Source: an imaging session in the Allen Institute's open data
# One picture, many patterns: a drifting eye keeps changing which visual cortex cells respond

A head-fixed mouse watches the same photograph flash again and again. Nothing changes on the screen, yet in its primary visual cortex one neuron falls silent and another takes over. In this session the largest measurable cause of that turnover was the eye. It slid slowly sideways and jumped back every few seconds, and a shift of a few degrees could switch a cell from full response to none. Eye position explained about nine times more of the cells' flash-to-flash variation than running did.

This complicates the mouse's job, which was to report when the picture changed. A jump of the eye typically produced a partial imitation of a picture change in the cortex. The mouse let the usual jumps pass, but often licked after the rarer ones that went the other way.

## The circuit and the experiment

Excitatory neurons in layer 2/3 of primary visual cortex (V1) combine input relayed from the thalamus through layer 4 with local excitation, inhibition and feedback. They pass the result to higher visual areas. Each responds to features in a small part of the retinal image, so its view of a fixed screen moves whenever the eye does.

Here 517 such cells were imaged 175 µm below the surface, in a patch about 350 by 400 µm, in one female mouse aged 20 weeks. They carried the slow calcium indicator GCaMP6s. A response below means the fluorescence that a flash added (ΔF/F), after allowing for leftover calcium and for the glow of the surrounding axons and dendrites, the neuropil.

For an hour, photographs appeared for 250 ms every 750 ms. One picture repeated until another replaced it, and licking after the change earned water. About 4% of flashes were omitted. Five minutes of grey screen came before and after. The mouse knew the task, but this was its first day with these eight pictures. It caught 164 of 197 changes (83%) with a median delay of 0.40 s, often licked prematurely, and ran for 91% of the hour.

The basic responses were the familiar ones for this layer: fast, sparse and selective. They began within about 0.1 s of a flash. Of the 517 cells, 293 were selective and added at least 2% ΔF/F per flash of their best picture; I call these the picture cells. Their second-best picture typically drew less than half as much. An ordinary repeat evoked a large calcium transient in just 1–2% of all cells, yet the population identified the picture on 99.7% of held-out flashes.

The eye made 600 rapid horizontal jumps, or saccades, during the task. Their median size was about 5°, and 84% went the same way. Between them the eye crept back at roughly 0.4° per second while the mouse ran, spending nine-tenths of the time within an 8° range. These angles assume a typical eye size and may be underestimates. They are close to the 6–7° saccades reported in other head-fixed mice (King et al., 2023, eNeuro).

## 1. Eye position decides which cells answer a picture

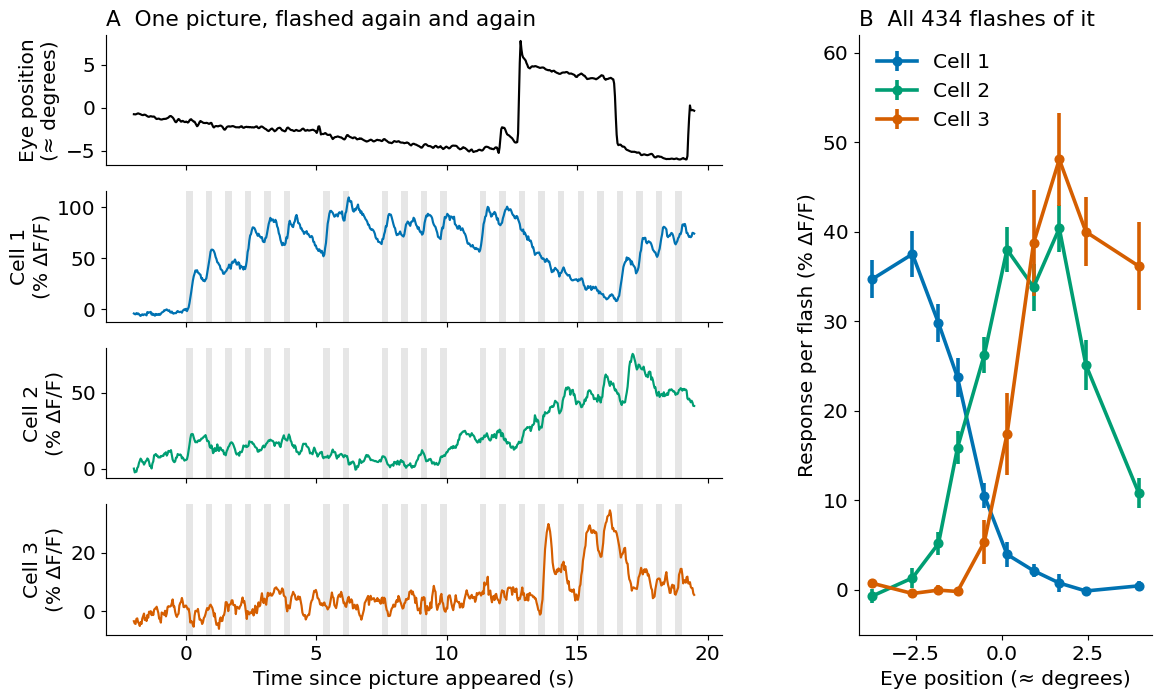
The figure shows three unusually clear cells that prefer the same photograph; grey bars mark its flashes. Cell 1 responds while the eye is on one side, stops when it jumps away, and resumes when it returns. Cell 3 does the reverse. Averaged over all flashes (panel B), cell 2 prefers a position in between.

Such dependence was the rule. In 234 of the 293 picture cells (80%), eye position predicted responses on held-out flashes beyond what running, pupil size, licking, brain motion, picture history and elapsed time could predict. With eye positions divided into five equally used zones, the median cell gave only 23% as much in its worst zone as in its best. Different cells favoured different zones, so the summed response varied far less, between 0.89 and 1.17 times its mean. The eye mainly moved activity from some cells to others.

The likely mechanism is simple. An edge or patch in the photograph slides into one cell's receptive field and out of another's. The alternative is an internal eye-position signal that turns each cell up or down regardless of what it sees. That predicts the same preferred side for every picture. But among 47 cells with clear eye dependence for two pictures, the side agreed in 23, as expected by chance. Likewise, population activity revealed eye position well for a given picture (correlation 0.87), while the same readout failed for other pictures (0.04). Receptive fields were not mapped, so the retinal explanation remains an inference.

A second eye signal needed no picture. Activity revealed eye position both on the opening grey screen and during omitted flashes (about 0.6), and a readout learned on one worked on the other. This signal may be non-visual, or may come from fixed features such as the screen's edge. It does not explain the picture responses, because a cell's preferred side on grey was unrelated to its preferred side for its best picture (0.02).

## 2. Much of the noise shared between cells follows the eye

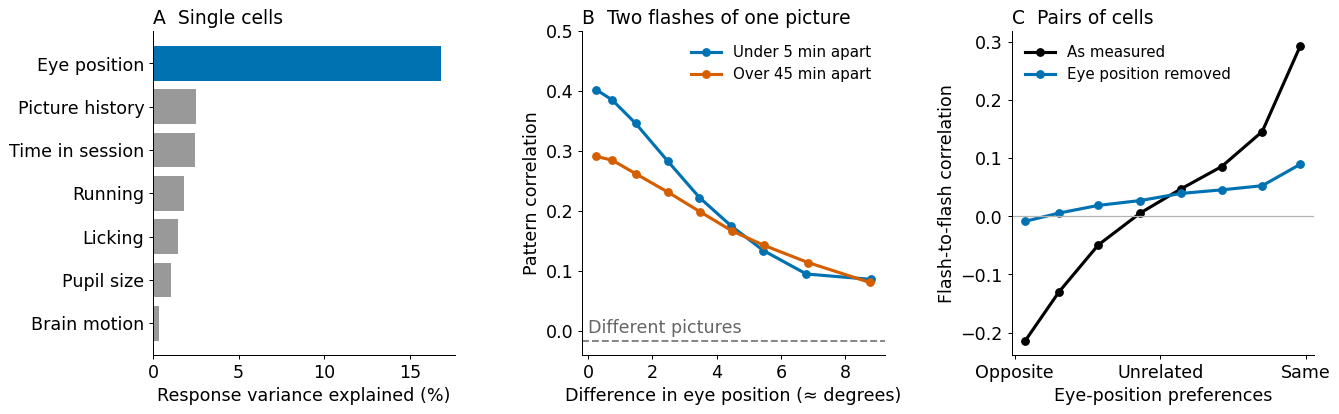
Eye position accounted for an average of 17% of the variance in a picture cell's responses to its best picture, and for 69% in the most extreme cell. Running accounted for 1.8%, pupil size for 1.1% and brain motion for 0.3% (panel A). Most single-cell variance remained unexplained, and some of that is measurement noise.

The population pattern was just as sensitive (panel B). Two flashes of one picture evoked patterns correlated at 0.38 when the eye was in the same place, and at 0.17 when it differed by 4–5°. That small shift altered the pattern more than the passage of 45 minutes did. A readout of picture identity learned at one end of the eye's range was over 99% correct there, but only 46–56% correct at the other end. This is still well above the one in eight expected from guessing, and a readout learned across all positions was nearly perfect. Picture identity therefore survives eye movements, but a downstream circuit must pool several sets of cells to recover it reliably.

The eye also made cells appear coupled (panel C). Among cells preferring the same picture, pairs with broadly similar eye preferences fluctuated together, with a correlation of 0.22. Pairs with broadly opposite preferences seemed to compete, at −0.17. With eye position accounted for, these values became 0.07 and zero. Accounting for running and pupil size barely changed them. What looks like mutual inhibition between these cells needs no inhibitory connection, only an image that cannot suit both at once. A small positive average correlation of about 0.03 remained and must have another source.

A preprint reports a similar result for the tiny fixational eye movements of marmosets (Ressmeyer et al., 2026, bioRxiv). This session shows it can also matter greatly in an animal without a fovea.

## 3. A saccade partly imitates a picture change

The first flash of a changed picture evoked 1.55 times the population response of a plain repeat, meaning a late repeat seen with a steady eye (95% interval 1.48–1.63). The advantage lasted one flash. The next response fell to 0.74 times the repeat level, and the following three averaged 0.99. The dip may belong to stopping and drinking, because it was absent after missed changes (1.01).

When a saccade fell in the grey gap between two identical flashes, the second flash evoked 1.38 times the repeat response (1.30–1.48; 252 cases). This boost also lasted about one flash. It was nearly the same for both saccade directions, and remained 1.34 when compared with steady viewing from the same final eye position. Most saccades came with a surge in running, but those at steady speed gave the same boost. The share of cells giving a large transient nearly doubled, almost as it did for a real change.

The active cells changed too. Successive patterns correlated at 0.54 with a steady eye, 0.30 across a saccade and 0.10 across a picture change. In both size and pattern, a saccade took this patch of cortex more than halfway to a real change.

Adaptation is the probable common cause. Synapses weakened by repetition could serve as a short memory of the last picture, and a model built on this idea reproduces neural responses and errors in this task (Hu et al., 2021, PLoS Computational Biology). Such a memory would be tied to the retina, so moving the eye would engage rested synapses much as replacing the picture does.

Adaptation may not be the whole explanation. Saccades on a grey screen also produced a small rise, roughly half the size of the extra response seen with pictures. Other work shows that V1 receives a non-visual saccade signal from the pulvinar, a higher-order part of the thalamus (Miura and Scanziani, 2022, Nature). Both could contribute here.

## 4. The mouse does not simply lick when these cells respond more

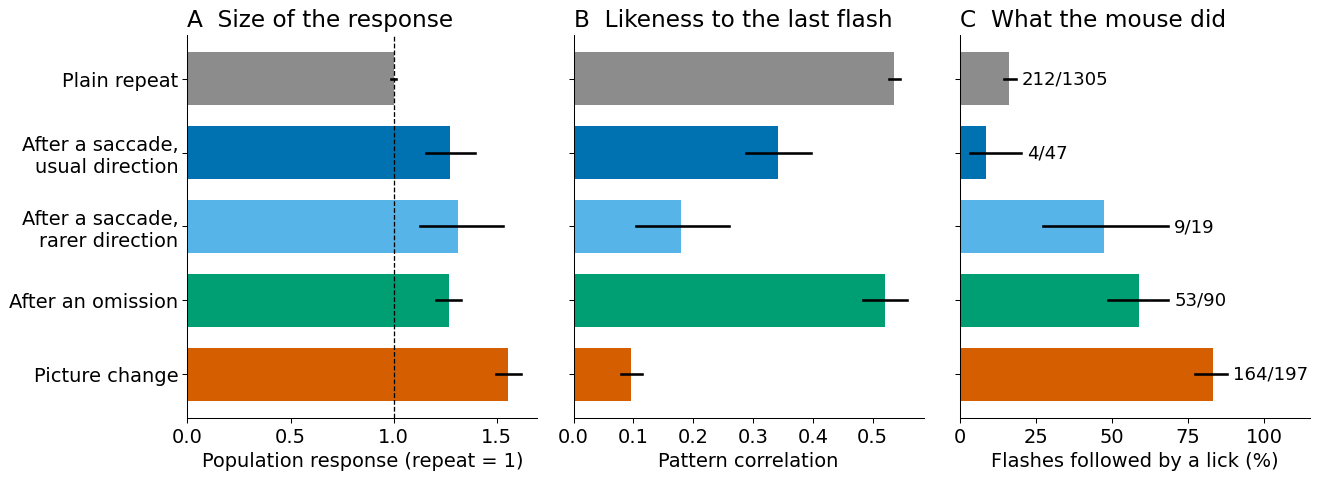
If the decision rested on total activity in these cells, equal responses should draw equal licking. The figure compares moments when the mouse had not recently licked or been rewarded; error bars are 95% intervals. Saccades in either direction raised the response to about 1.3 times the repeat level. After the usual kind the mouse licked on only 4 of 47 flashes (9%), against 16% for plain repeats. After the rarer kind, in the direction of the slow drift, it licked on 9 of 19 (47%). These were larger jumps, and they altered the pattern almost as much as a new picture did.

Omissions drew licks without altering the pattern. When the same picture returned after a skipped flash, the mouse licked 59% of the time, a known tendency in this task (Hu et al., 2021). The response was again about 1.3 times the repeat level, although that rise depends on how the slow calcium signal is interpreted.

Response size explained other errors only in part. False alarms on plain repeats came with an ordinary response (1.02). Missed changes still evoked 1.36, somewhat below the 1.58 for detected ones, and the population identified the picture on 32 of the 33 misses.

My guess is that later stages tolerate small image shifts but can be fooled by larger ones. They might instead discount the usual eye movement. Saccades also tended to follow licking: they occurred about 3 times a minute during the first three seconds after a reward, and 27 times a minute as drinking ended. The usual ones may therefore mark moments when the mouse was not ready to respond.

## 5. Responses start high and settle within about ten minutes

The first time each picture appeared, its opening six flashes evoked about 1.5 times the response to plain repeats. The figure was still about 1.3 on its second and third appearances, and averaged below 1.1 thereafter. All eight pictures drew more at first than later (p = 0.008). All the first encounters fell within the opening two and a half minutes, however, when even late repeats drew over 20% more than usual. Fading novelty cannot be separated from slow adaptation or from arousal at the start of the task.

After that there was no sustained habituation. The response to repeats stayed within about 15% of its average, lowest in the third ten-minute period, while the pupil steadily widened. Novel picture sets are known to drive this layer more than long-familiar ones (Garrett et al., 2020, eLife). If these pictures were to undergo that decline, little of it happened after the opening minutes.

Individual cells were less stable than their sum. With horizontal eye position accounted for, 71 picture cells strengthened and 68 weakened. A cell's trend for its best picture did not predict its trend for its second-best (correlation 0.04 in 127 cells). Although the tissue slid about 30 µm sideways, that argues against cells merely drifting out of focus, which should affect all their responses together. Picture-specific plasticity is one possibility. But the eye also crept about 1.4° vertically over the hour, and the trends partly followed the cells' vertical preferences (0.25).

## 6. Running speed adjusts a minority of cells

Running is often described as turning up the gain of V1. Here the population response was about 17% lower during the rare stationary flashes, most of them pauses to lick or drink. It was flat, within about 5%, from a slow walk to more than 30 cm/s. Speed reliably affected about 10–30% of the picture cells, depending on the measure, and raised the response in roughly two-thirds of those. The median cell gained only a few percent per 10 cm/s.

The likeliest reading is that an engaged, almost constantly running mouse is already in the activated state, so extra speed adds little. The contrast with eye position applies within that state, since the mouse truly rested for only about a minute of the task.

## 7. Without pictures, rest recruits cells that are silent during running

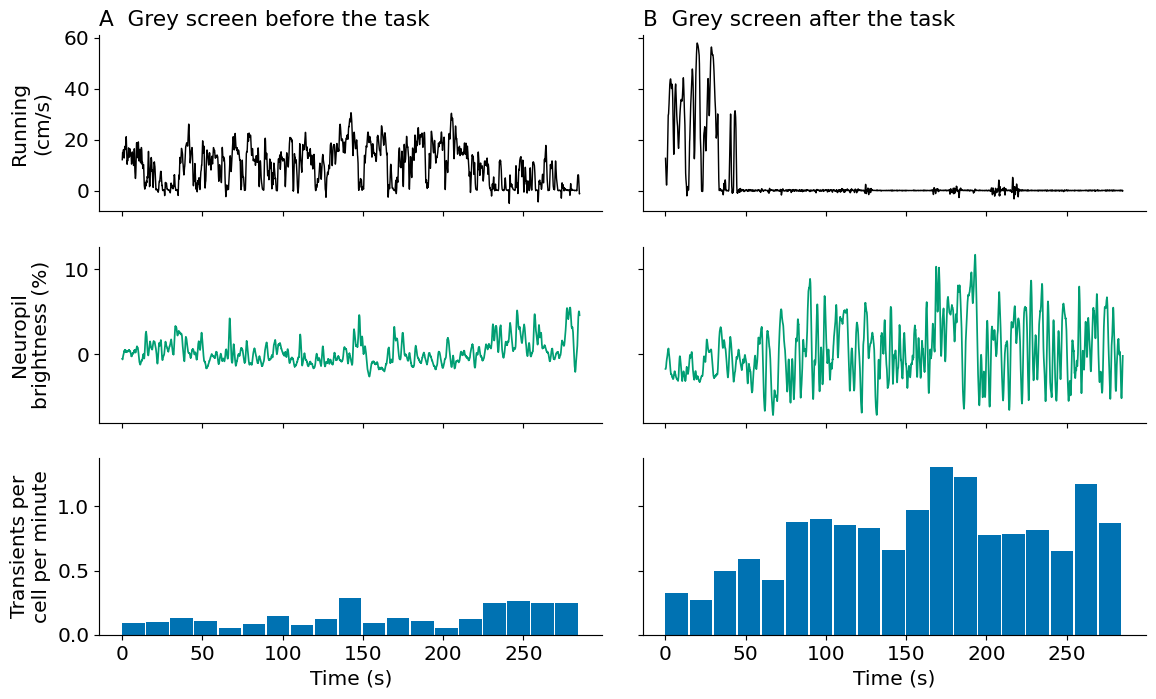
Before the task, with the mouse mostly running, the cells were nearly silent. They averaged 0.1–0.2 large transients per minute, and 78% produced none. After the task the mouse ran for about 50 seconds more, and the rate was 0.35. Then it stopped and the rate rose to 0.88, two-thirds of the 1.33 seen during the task itself. Seventy-one cells were reliably more active than on the first grey screen, and only one was less active. Summed activity rose little when the mouse stopped, because a handful of very active cells had supplied much of it during running.

At rest the neuropil began to swell and subside in waves about two seconds wide, typically four seconds apart. Its fluctuations were 2.7 times their earlier size and were unrelated to sideways brain motion. The cells' transients were more than twice as frequent on the rising side of a wave as on the falling side. The eyelids partly closed and the pupil narrowed, though it stayed wider than before the task.

Slow, shared fluctuations are typical of quiet wakefulness, and recede with movement and with arousal-related acetylcholine and noradrenaline (Poulet and Crochet, 2019, Frontiers in Systems Neuroscience). That is the probable mechanism here, though rest, satiety and an hour of stimulation all arrived together. The waves look slower than the brief epileptiform events reported in related mouse lines (Steinmetz et al., 2017, eNeuro), but there was no electrical recording to confirm this.

Resting activity bore only a faint resemblance to evoked activity. Cells preferring the same picture were more correlated than other pairs, but by only about 0.004. The difference exceeded shuffles and, with the shared waves set aside, held for cells more than 200 µm apart. It was undetectable before the task, but those cells were then too quiet for a fair comparison. Existing connections between similarly tuned cells would explain it without any replay of the new pictures.

Five cells behaved in reverse to the rest. Their fluorescence fell after flashes, climbed in the gaps and kept climbing through omissions. They were the only cells with a clear rise during an omission, and might be taken for detectors of a broken expectation. But four of them were among the ten most strongly fluctuating cells on the opening grey screen, before any flash had appeared. More probably they fire on a blank screen, are inhibited by pictures, and simply carry on when a picture fails to come. Three were strong carriers of the picture-independent eye signal, each favouring one side whichever picture was showing.

## What this session adds

In this patch of layer 2/3, the response to a flash depended mostly on which picture was shown and where the eye pointed, with a one-flash bonus when either had just changed. This is one mouse, whose sawtooth eye movements may be unusually pronounced, and none of the mechanisms was tested by intervention. It does show that a repeated picture need not be a repeated input. It also shows that the size of this patch's response is a poor guide to whether the world changed or the animal's own eye moved.

